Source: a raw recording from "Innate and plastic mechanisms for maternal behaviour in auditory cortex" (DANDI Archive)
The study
The authors image calcium in excitatory or inhibitory neurons of the auditory cortex of female mice, before and during co-housing with a mother and litter, while playing pure tones, recorded pup distress calls, or calls morphed in tempo. They ask how much of the cortex's sensitivity to pup calls is innate and how experience with pups and oxytocin shape it.

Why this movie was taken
It is one of many recordings made at different stages of co-housing to compare responses to sounds. This one is from virgin female NV33 (C57BL/6) after 5 days of co-housing, with prototypical pup calls (those with the most common interval between syllables) played. Sound times are not stored, so no change can be tied to a call. One grey panel shows in vivo two-photon imaging of a calcium indicator (type not recorded) in inhibitory neurons; a cell brightens as calcium rises with firing. The clip is an excerpt, raw frames 622-855 of 1220, 230 frames about 0.26 s apart, 0 to 58.62 s. A 5-frame (1.3 s) running mean and slight smoothing blur fast changes; contrast is fixed. Motion and bleaching are uncorrected, and fine flickering grain is photon noise. Scale not recorded; the view may be rotated or mirrored.

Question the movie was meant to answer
Do inhibitory neurons change their calcium signal during a session of prototypical pup calls at this stage of co-housing, and if so which cells and when?

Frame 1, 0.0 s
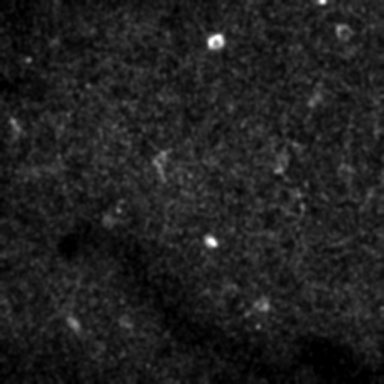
Inhibitory neurons are sparse in this plane of auditory cortex, and most sit at low calcium or are only weakly labelled. In cortex generally, GABAergic cells are roughly a fifth of neurons. They are excited by thalamic and local pyramidal inputs, and their inhibition shapes the timing and gain of pyramidal responses to sound. Firing opens voltage-gated calcium channels, and the indicator reports the rise, which outlasts the spikes.

One soma forms a strong ring around a darker centre, as expected when indicator fills the cytoplasm but is largely excluded from the nucleus; a dimmer ringed cell lies nearby. Another bright, compact body lacks a dark centre, perhaps because its nucleus contains indicator or the plane grazes its edge. Faint somata and short processes lie between them, within a weak mesh that is probably dendrites and axons. The dark, branching band is probably a blood vessel or its shadow.

The experiment asks whether five days with pups leave these interneurons responsive to prototypical calls, since inhibitory plasticity could tune call sensitivity. A single frame cannot separate high resting calcium from heavy indicator expression, so the brightest cells need not be the most active; changes within each cell will be the test.

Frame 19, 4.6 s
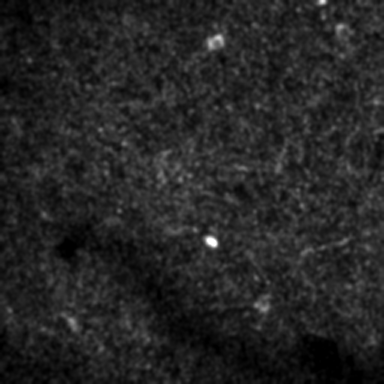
Most labelled interneurons dim together over the first two to three seconds, so a small depth shift probably explains much of the strongly ringed cell's fall. That cell loses about a third of its signal, but its dimmer ringed neighbour loses about a fifth, and most faint somata fall as well. Independent calcium clearance in so many cells is less likely than a shared change of focus.

One part may still be activity. By 4.6 s the dimmer neighbour has recovered to its starting brightness, while the strongly ringed cell stays about 40% below its own. Slowed firing, with pumps and exchangers clearing calcium and the indicator releasing it more slowly, could account for that remaining loss.

The compact body instead dips slightly around 1.5 s and is brighter by 4.6 s, so the cells do not all rise and fall together. Whether that is a calcium rise is unsure, because the focal plane also seems to move: the short branched process and several faint somata fade or change outline, while a thin neurite, faint early on, becomes distinct. None of these changes can be assigned to a pup call.

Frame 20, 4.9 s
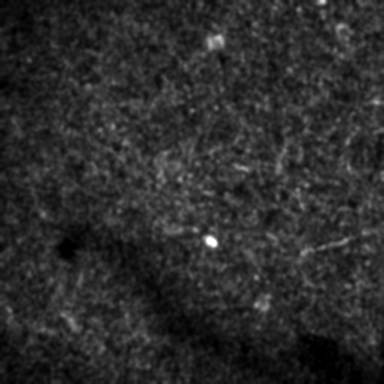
Thin processes of the inhibitory network stand out more in this single step, while the somata show no matching calcium rise. The long neurite brightens and can be followed farther along its length, and short segments sharpen between the ringed interneuron and the compact body. The ringed cell stays low, its dimmer neighbour and the faint soma beyond the compact body are slightly weaker or differently outlined, and the compact body is too bright to judge.

Dendrites and axons can carry calcium signals without a clear somatic rise, for instance through local synaptic input, so a brief shared drive is possible. But scattered, differently oriented processes sharpening together while somatic outlines change fits better with a small axial movement bringing another layer of neurites into focus. The averaging strengthens this: only one new raw frame has entered, so that frame must differ abruptly. If the tissue moved, the processes should fade as it returns; slow decay at fixed outlines would favour calcium.

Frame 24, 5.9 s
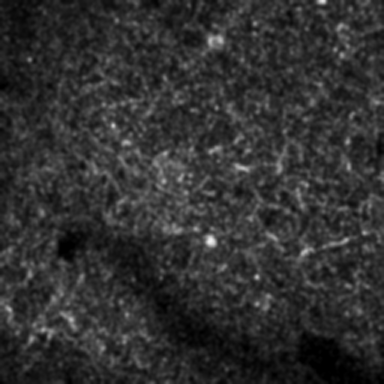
The inhibitory network's neurites are now sharply resolved across much of the field, most likely because the tissue has shifted to a slightly different depth and stayed there. Fine processes sharpen progressively from 4.9 to 5.9 s, including beside the vessel, while somata lose definition: the dimmer ringed cell breaks into spots and the soma beyond the compact body fades. One abrupt step, spread over the 1.3 s average, would look this gradual. My earlier test, that neurites should fade if tissue moved, assumed a prompt return and does not exclude a lasting shift.

The compact body dims and becomes rounder, mainly after 5.4 s. Falling calcium could dim it, but a new outline suggests it is partly leaving focus. The strongly ringed interneuron stays low, with no clear new calcium rise. In awake mice, body movement can displace the brain and also accompany arousal that excites some interneurons, so real neuropil activity may be hidden here.

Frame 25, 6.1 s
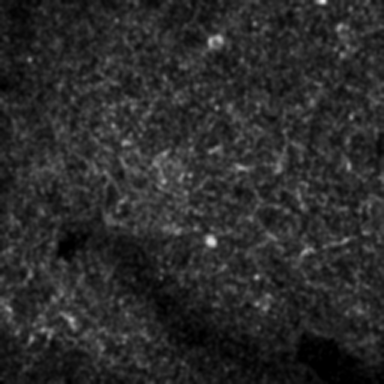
The inhibitory network's fine processes begin to lose definition, most likely because the tissue is drifting back toward its earlier depth. The long neurite and the short segments between it and the compact body dim slightly and merge into the mesh. Over the same step, the strongly ringed interneuron regains a cleaner ring around its dark nucleus. Processes weakening while a soma sharpens is what a returning focal plane would produce, so the shift I described as lasting may be temporary.

Calcium decaying in the neurites could also dim them at nearly fixed outlines, but would not by itself restore the soma's ring. A small new calcium rise in that interneuron is possible, though its ring is clearer rather than much brighter. The compact body barely changes.

The fading is small and most neurites remain visible, so the return is incomplete at best; with averaging, one raw frame leaving and another entering could account for it.

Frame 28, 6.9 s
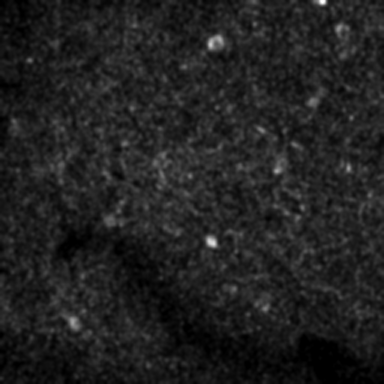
The tissue has probably moved back toward a layer richer in somata, so the neurite shift I called lasting at 5.9 s was temporary. Over about 0.8 s, the long neurite and the short segments between the ringed interneuron and the compact body fade almost completely. Meanwhile the dimmer ringed cell regains its ring, and rounded bodies, probably somata, emerge beside the vessel's end, across the vessel where a branched process had been, and below the dimmer cell. A few other neurites also become clearer. Falling calcium could dim the mesh, but would not replace one set of processes with another or reveal somata.

The strongly ringed interneuron shows a fuller, brighter ring. Some new calcium entry is possible, but returning focus explains it equally well because its neighbour sharpens in parallel. If this cell alone keeps brightening once the depth settles, firing becomes the better explanation. The compact body changes shape slightly without a clear calcium rise.

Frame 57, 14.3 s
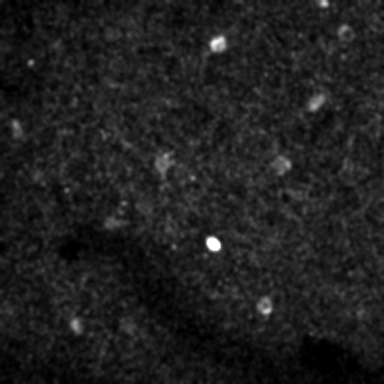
The tissue continues settling into a soma-rich plane and slides sideways, and this movement probably drives most of the brightening. Remaining neurites largely fade as somata fill in: the cell across the vessel from the compact body's side stays visible, a clear ring forms beyond the compact body, and rounded somata emerge in mid-field by about 13 s. All cells shift sideways together, mainly between 10 and 13 s.

The compact body dips near 9 s, then roughly triples in signal by 11.3 s, just as the sideways slide begins, and stays bright to 14.3 s. Sustained firing could hold calcium high, but the timing makes entry of its bright centre into focus more likely; its clipped signal would hide any decay.

The strongly ringed interneuron brightens near 9.5 s, dips at about 11 s, then brightens again from 11.8 s, and a process leading from it becomes visible. Its dimmer neighbour does not follow, but the soma below that neighbour brightens near 10 s, dips at 11.5 s and recovers in almost the same sequence. Two cells could share a synaptic drive, yet a shared change of depth explains this equally well. The ringed cell's dark nucleus also fills in, so the plane may be crossing a different part of its soma. Neither cell is a secure case of firing.

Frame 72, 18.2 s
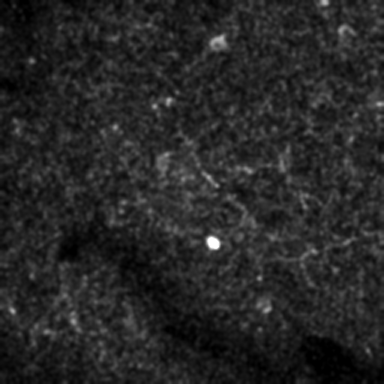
The tissue has probably shifted again into a neurite-rich layer, much as it did around 5.9 s. The mid-field interneuron across from the irregular soma loses its body by 16.9 s, and the soma below the dimmer ringed cell fades more gradually. A short neurite appears by 17.4 s; by 18.2 s branched processes and a denser mesh have emerged widely. Network-wide dendritic or axonal calcium could contribute, but would not erase somata or replace a cell body with thin processes.

Before fading, that mid-field interneuron brightens and gains a partial ring at 14.8–15.6 s. It is not alone: the soma below the dimmer ringed cell, the one by the vessel's end and the cell across the vessel also peak near 15–16 s, while the compact body dims. Brief shared firing is possible, but such opposite changes, and a small body that appears beside the compact cell and then vanishes, fit a change of depth at least as well.

The strongly ringed interneuron dims and regains its dark nucleus by about 16.9 s. This further weakens the case for firing at 11.8–14.3 s: the plane may then have crossed a different part of its soma. The compact body shows no clear calcium rise, though clipping could hide one.

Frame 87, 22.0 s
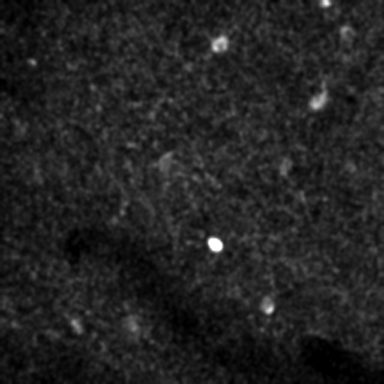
The tissue is probably returning in steps to the soma-rich depth, passing through a layer that cuts one interneuron and its dendrites together. From 18.9 to 20.0 s the mid-field cell regains a faint ringed body, with a thin process rising from it and another running sideways. The short neurite I described as replacing this soma is therefore probably its own proximal dendrite, seen at a slightly different depth.

The long branched neurite fades after 18.9 s and most others by 21.5 s. The compact body shrinks until 20.7 s, then enlarges, while the ringed cell beyond it brightens and the soma across the vessel reappears. This reversal resembles the earlier return to somata better than shared firing.

The soma below the dimmer ringed cell reappears by 19.5 s, brightens, dips near 21.5 s and recovers by 22.0 s. The strongly ringed interneuron also dips and recovers. Brief calcium rises are possible in both, but changing depth prevents a confident assignment.

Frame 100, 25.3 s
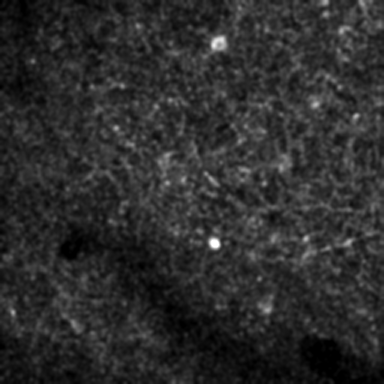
The tissue probably overshoots the soma-rich depth, then moves back into the neurite-rich layer for a third time. Near 22.5–23 s several somata brighten together as the field slides sideways: the ringed cell beyond the compact body and the soma at the field's edge roughly double from 21 s, a second soma across the vessel emerges, and the compact body is larger than at any earlier time. All fade within about a second or two. Shared firing is possible, but the simultaneous slide favours cells passing through focus.

The soma by the vessel's end weakens, the soma below the dimmer ringed cell shrinks to a spot, and short neurites sharpen from 24.3 s, with fine processes emerging across most of the field between 24.8 and 25.3 s. The unresolved neuropil brightens too. A brief body movement could cause this, and accompanying arousal could add real neurite calcium, but neither would erase somata.

The compact body shrinks again, more consistent with leaving focus than with falling calcium alone. The strongly ringed interneuron, which shows a thin proximal process near 23 s, is bright to 24.8 s and has started to dim by 25.3 s. It still outshines its level in earlier excursions, so calcium may be elevated, but the shift may be incomplete, and its smaller dark nucleus suggests a different cut through the soma.

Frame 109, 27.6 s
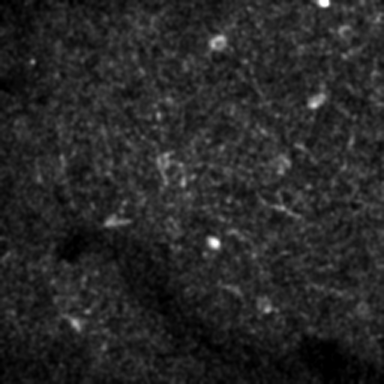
The tissue has probably left the neurite-rich layer and returned toward the soma-rich depth. The long neurites and mesh hold until about 26.1 s, then fade quickly by 26.6 s. A different branched process, between the mid-field interneuron and the compact body, becomes distinct from 26.6 s. Somata follow: the one below the dimmer ringed cell and the one by the vessel's end emerge at 27.1 s and are clear by 27.6 s, and the dimmer cell's ring re-forms. This neurites-then-somata order repeats the earlier returns; falling calcium alone would not swap one process for another.

The strongly ringed interneuron dims near 26.6 s, then recovers with an open dark nucleus. It dipped similarly in the previous return, so its fuller ring at 25.3 s is now weaker evidence for firing. The compact body elongates, then dims slightly.

A soma at the field's edge brightens strongly from 26.9 s. Firing is possible, but it too may be entering the plane, and it is partly cut off.

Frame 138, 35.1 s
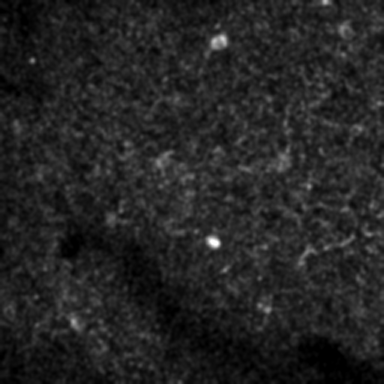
Several interneurons brighten together in the strongest shared surge so far, probably because the tissue swings farther into the soma-rich layer, though a shared burst of firing is possible. Between 26.6 and 28.9 s the cell across the vessel and the soma by the vessel's end rise about fourfold, as does the soma below the dimmer ringed cell, while the edge, mid-field and strongly ringed cells about double. The compact body halves and a branched process fades. Those opposite changes favour a depth overshoot, but arousal following movement could also recruit many interneurons, and most of these cells fade over the next one to two seconds, slow enough for calcium clearance.

The strongly ringed interneuron then departs from the group. It dips at 30.0 s and climbs to its brightest level so far at 30.7–31.2 s, with its proximal process bright as well, while the cells across the vessel, by the vessel's end, in mid-field and below the dimmer ringed cell remain well below their peaks. Calcium entering soma and dendrite during firing would explain this, making it the best single-cell candidate yet. However, its nucleus fills in and the compact body brightens at the same time, so a changed cut remains possible.

From about 32.5 s the tissue drifts slowly toward the neurite-rich layer for a fourth time: the mid-field cell shows proximal processes, the soma by the vessel's end fades by 33.8 s, and a long branched neurite is distinct by 35.1 s.

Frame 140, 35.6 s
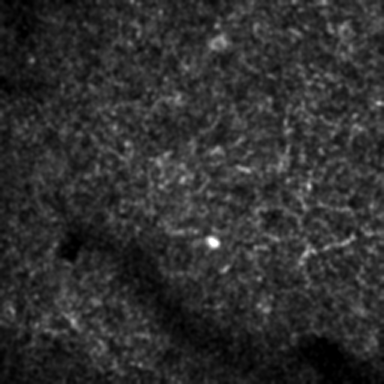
The tissue probably completes its fourth shift into the neurite-rich layer with a fast final step, after the slow drift I described. Within about half a second, fine interneuron processes emerge across most of the field, including short segments between the mid-field cell and the compact body, and the long branched neurite gains side branches. Meanwhile the mid-field soma thins to its proximal process, and the somata by the vessel's end and at the field's edge weaken strongly. Shared arousal or synaptic drive could add real calcium to the neurites, and the unresolved neuropil does brighten, but neither would erase cell bodies.

The strongly ringed interneuron loses about 30% of its signal, leaving a weak, broken ring. Because only two raw frames have entered the average, the signal must have fallen abruptly, which fits leaving focus better than gradual calcium clearance. It dimmed in the same way in the third excursion once the neurites were fully resolved, by 26.1 s, so its brightness at 25.3 s more likely reflects an incomplete shift than raised calcium. The compact body barely changes, though clipping could hide a change.

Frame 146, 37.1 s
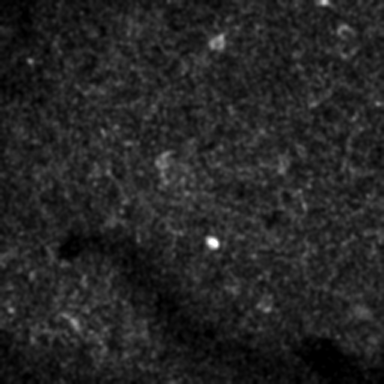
The tissue has probably snapped back from the neurite-rich layer toward the somata, ending its fourth excursion. Neurites hold until about 36.1 s, then the long branched neurite and short segments near the compact body fade together, almost completely, by 37.1 s. That span is little longer than the averaging window, so the underlying move could be one abrupt step. Falling calcium after brief arousal may add to the mesh's dimming, but it would not bring back cell bodies.

The soma at the field's edge returns from about 36.3 s, and the dimmer ringed cell re-forms its ring by 36.6–36.9 s. The edge cell regains only its usual brightness, less than half its peak near 28 s, so this return does not explain that peak; firing or a farther swing in depth remains possible. The strongly ringed interneuron regains a compact outline but little of its lost signal, which fits a partial return of focus. The mid-field cell remains faint while its rising process fades, so the return is incomplete. The compact body barely changes.

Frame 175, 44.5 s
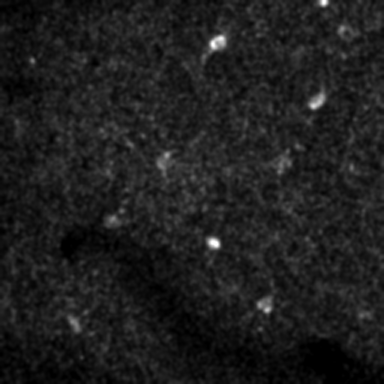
The tissue has probably settled in a soma-rich layer, where several interneurons brighten in sequence near 44 s, some perhaps through firing. The neurite mesh stays weak, and somata by the vessel's end and across the vessel become clearer.

The soma below the dimmer ringed cell reappears by 38.4 s, weakens, then recovers slowly before brightening strongly by 43.3 s and staying bright at 44.5 s. The strongly ringed interneuron dips near 43 s, then brightens by 44.5 s along with its proximal process, as it did near 31 s. Its nucleus is dark at 44.5 s, unlike at 14.3 s, so a changed cut through the soma explains this less easily; calcium entering soma and dendrite together could.

These two cells do not stand alone, however. The soma at the field's edge doubles between 43.0 and 44.2 s, and the one by the vessel's end brightens too, although the mid-field soma does not. At the same time a second soma across the vessel, visible at 42.0–43.3 s, is lost, and the compact body shrinks. Several cells rising while others vanish resembles the swing in depth near 28 s. The process may simply have entered focus, and the staggered brightening does not establish a shared response to calls.

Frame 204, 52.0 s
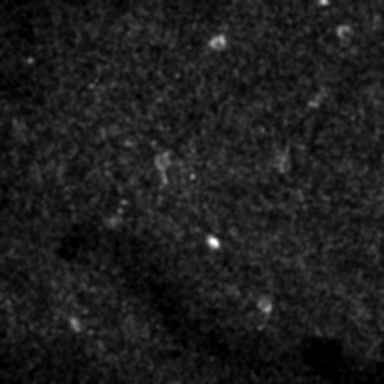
The interneurons that brightened near 44 s lose most of that gain, probably through focus drift together with some calcium clearance. The soma below the dimmer ringed cell dims most by about 47 s, then stays a faint, hollow outline. The soma at the field's edge has fallen by 45 s. The strongly ringed interneuron peaks slightly later, at about 45.3 s, falls by nearly half by 47.6 s, recovers briefly near 48.4 s and is low again by 49.9 s; its proximal process goes and its nucleus stays dark. Slowed firing followed by calcium clearance would fit this later, slower fall.

The mid-field soma with the rising process also nearly vanishes by 48.1 s, and the cells by the vessel's end and across the vessel weaken by 49.4 s, so the plane moves too. Scattered neurite spots at 50.7 s suggest a brief, partial excursion. By 52.0 s the mid-field and cross-vessel cells largely recover, whereas the strongly ringed cell and the soma below its dimmer neighbour stay well below their 44.5 s brightness. That gives modest support for activity, but the edge and vessel-end somata also stay below their own peaks near 44 s, so the depth has probably not returned fully.

The compact body dims and recovers twice, with no clear lasting change.

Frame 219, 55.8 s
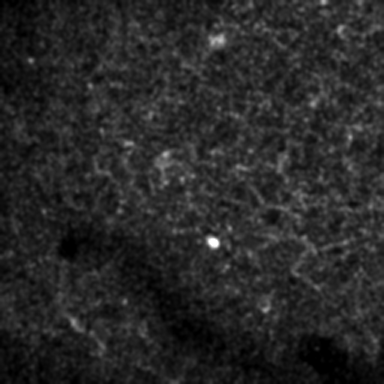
The tissue probably shifts into the neurite-rich layer for a fifth full excursion, this time over two to three seconds rather than in one abrupt step. Neurites appear faintly from about 53.2 s, and by 55.8 s fine interneuron processes fill most of the field, including long branched ones beyond the compact body. Meanwhile the mid-field soma narrows, the one by the vessel's end is lost, and the cross-vessel cell becomes continuous with a thin process. Arousal or synaptic drive could add calcium to the neurites, but would not remove somata.

The ringed cell beyond the compact body brightens at 52.7–53.2 s, then fades from 53.8 s. A short burst of firing is possible, but the compact body enlarges alongside it, as in the 22.0 s return, so passing through focus is at least as likely.

The strongly ringed interneuron loses its dark nucleus from 54.5 s without a clear brightening, again suggesting a different cut through its soma rather than new calcium.

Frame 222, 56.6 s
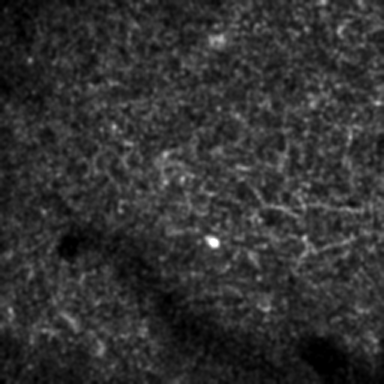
The tissue probably moves a little deeper into its fifth neurite-rich excursion, so the shift I described at 55.8 s was not yet complete. Most of the change comes by about 56.3 s, after which the layer nearly holds. Beyond the compact body, a long interneuron neurite becomes continuous, and a neighbouring branch point sharpens while the branch leading away from it fades. Calcium spreading through one neurite would not readily lose a branch this way; a plane cutting the arbor at a new level would.

Across the vessel, the cell loses its swollen body and narrows to a thin process, while its continuation breaks up and short neurites emerge around it. The mesh also brightens slightly across the field, so arousal-linked or synaptic calcium in the neurites remains possible.

The strongly ringed interneuron stays filled and slightly weaker, and the compact body only elongates, so neither shows a clear calcium rise.

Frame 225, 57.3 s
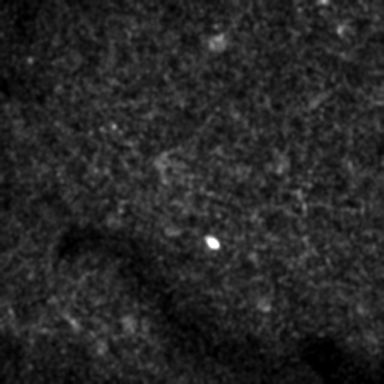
The tissue has probably begun a fast return from its fifth neurite-rich excursion toward the somata, in contrast to its slow entry. The neurites barely weaken until 56.8 s, then the branched interneuron process and the mesh fade together by 57.3 s, though a short branch of the long neurite persists. Because the average spans 1.3 s, the underlying move could again be one abrupt step. Calcium clearing after brief arousal could dim the neurites, but would not also restore cell bodies.

Somata are returning: the mid-field cell broadens from its rising process into a faint body by 57.1 s, the soma by the vessel's end re-emerges weakly, and a second soma across the vessel, last seen at 42.0–43.3 s, appears by 57.3 s. The compact body brightens by about a quarter as that second soma appears; the two also brightened together near 22.5 s, so both probably lie in focus at a similar plane setting. The strongly ringed interneuron becomes rounder and slightly clearer without an open nucleus or a gain in signal, while its dimmer neighbour contracts from an arc to a spot. The plane is therefore probably still in transit, and no cell shows a convincing calcium rise.

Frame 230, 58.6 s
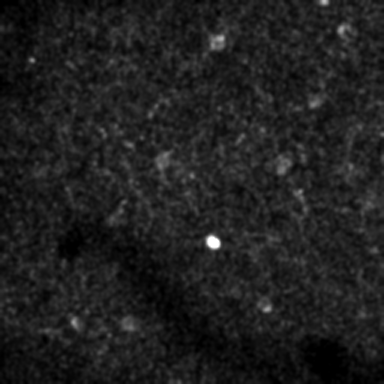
The tissue has probably completed most of its return to the soma-rich layer, ending the fifth neurite-rich excursion. The mesh fades to its usual level by about 57.9 s while several interneurons regain cell-body outlines. The strongly ringed interneuron recovers its dark nucleus by about 57.9 s, and its dimmer neighbour rebuilds an open ring from a spot. The soma below that neighbour rounds up from a slanted process, the cross-vessel cell becomes compact, the second soma across the vessel fills out by 58.1 s, and the ringed cell beyond the compact body sharpens. Little changes between 58.4 and 58.6 s, so the depth may be settling.

The strongly ringed cell's nucleus reopening with this return supports a changed cut through its soma, rather than calcium, as the reason it filled at 54.5 s. The compact body continues to enlarge to about 58.4 s in step with the second cross-vessel soma, again probably from focus. Small calcium rises could be hidden, but no cell clearly stands apart from the shared motion. The most plausible activity in this excerpt is the strongly ringed interneuron's peak near 31 s, followed by its weaker rise near 44–45 s, neither with a known link to calls.

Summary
Inhibitory interneurons in auditory cortex receive thalamic and local excitatory input, and their output shapes the timing and gain of pyramidal responses. Firing lets calcium in, and pumps and exchangers then clear it. Here, sparse somata sit in a mesh of dendrites and axons.

Tissue motion dominates the excerpt. Most cells dim together over the first 2–3 s, so the strongly ringed interneuron's early fall is only partly a candidate for decaying calcium. Five times (most strongly at about 5–6, 18–21, 25–28, 35–37 and 55–57 s) fine neurites replace somata, then somata return. Similar neurite patterns recur, which fits a depth shift, since calcium alone would not swap cell bodies for processes. The unresolved neuropil also brightens, about 1.3- to 1.6-fold, while the vessel stays dark, so real neurite calcium may be added.

Somata also brighten in groups, near 15–16, 22.5 and 28–29 s, often while others dim. After the largest surge, the strongly ringed interneuron alone climbs to its maximum near 31 s. Near 44 s it rises again, along with the soma below the dimmer ringed cell, the edge cell and the cell by the vessel's end; most of this gain is gone by about 50 s. At 58.6 s somata are returning and the strongly ringed cell is weak.

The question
The movie answers only partly. The strongly ringed interneuron probably changes calcium: it peaks near 31 s while the cells across the vessel, by the vessel's end, in mid-field and below its dimmer neighbour stay well below their earlier peaks. Its early dimming and its rise to about 45 s are weaker evidence, as is the rise in the soma below the dimmer ringed cell, because other cells change with them. Frames that look alike, such as those at 0.0 and 44.5 s, cannot be shown to share a depth. Much of the variation in most somata follows the surrounding tissue pattern, as expected if focus drives it, although arousal could change both. The 28–29 s surge could be a shared burst or a swing in depth. The compact body is often clipped, so its changes are unreadable. Without sound times or a matched pre-co-housing comparison, no change can be attributed to calls or to five days with pups.

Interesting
1. The tissue shifts depth repeatedly at irregular intervals, often abruptly, while neuropil brightens. In other awake mice, shifts of several microns along the optical axis mimic or mask calcium signals in small structures (PMC7318612). Body movements, perhaps with arousal or triggered by calls, could cause this (depth shifts: fairly sure; cause and added neurite calcium: guesses). Synchronised body video, sound times and a calcium-independent second channel would separate motion from arousal-linked calcium.

2. The strongly ringed interneuron's soma and proximal process brighten together near 31 s and again near 44.5 s, the second time with a dark nucleus. In hippocampal interneurons of running mice, dendritic calcium follows somatic calcium and declines with distance, as expected for back-propagating spikes (PMC6428725). The same may happen here, but the process may simply enter focus (moderate to low confidence). Fast volumetric imaging with a structural marker, or a targeted recording, would test this.

3. The compact body remains bright without a dark nucleus and looks smaller than several somata. Its size and brightness rise and fall with a second soma across the vessel, which points to focus. It could be the cap of a soma, a tonically active cell, or one with nuclear indicator, which in other work accompanies prolonged expression and reduced responsiveness (PMC9699699) (low confidence in any one). A depth stack with a nuclear marker, imaging at lower gain and later histology would distinguish them.

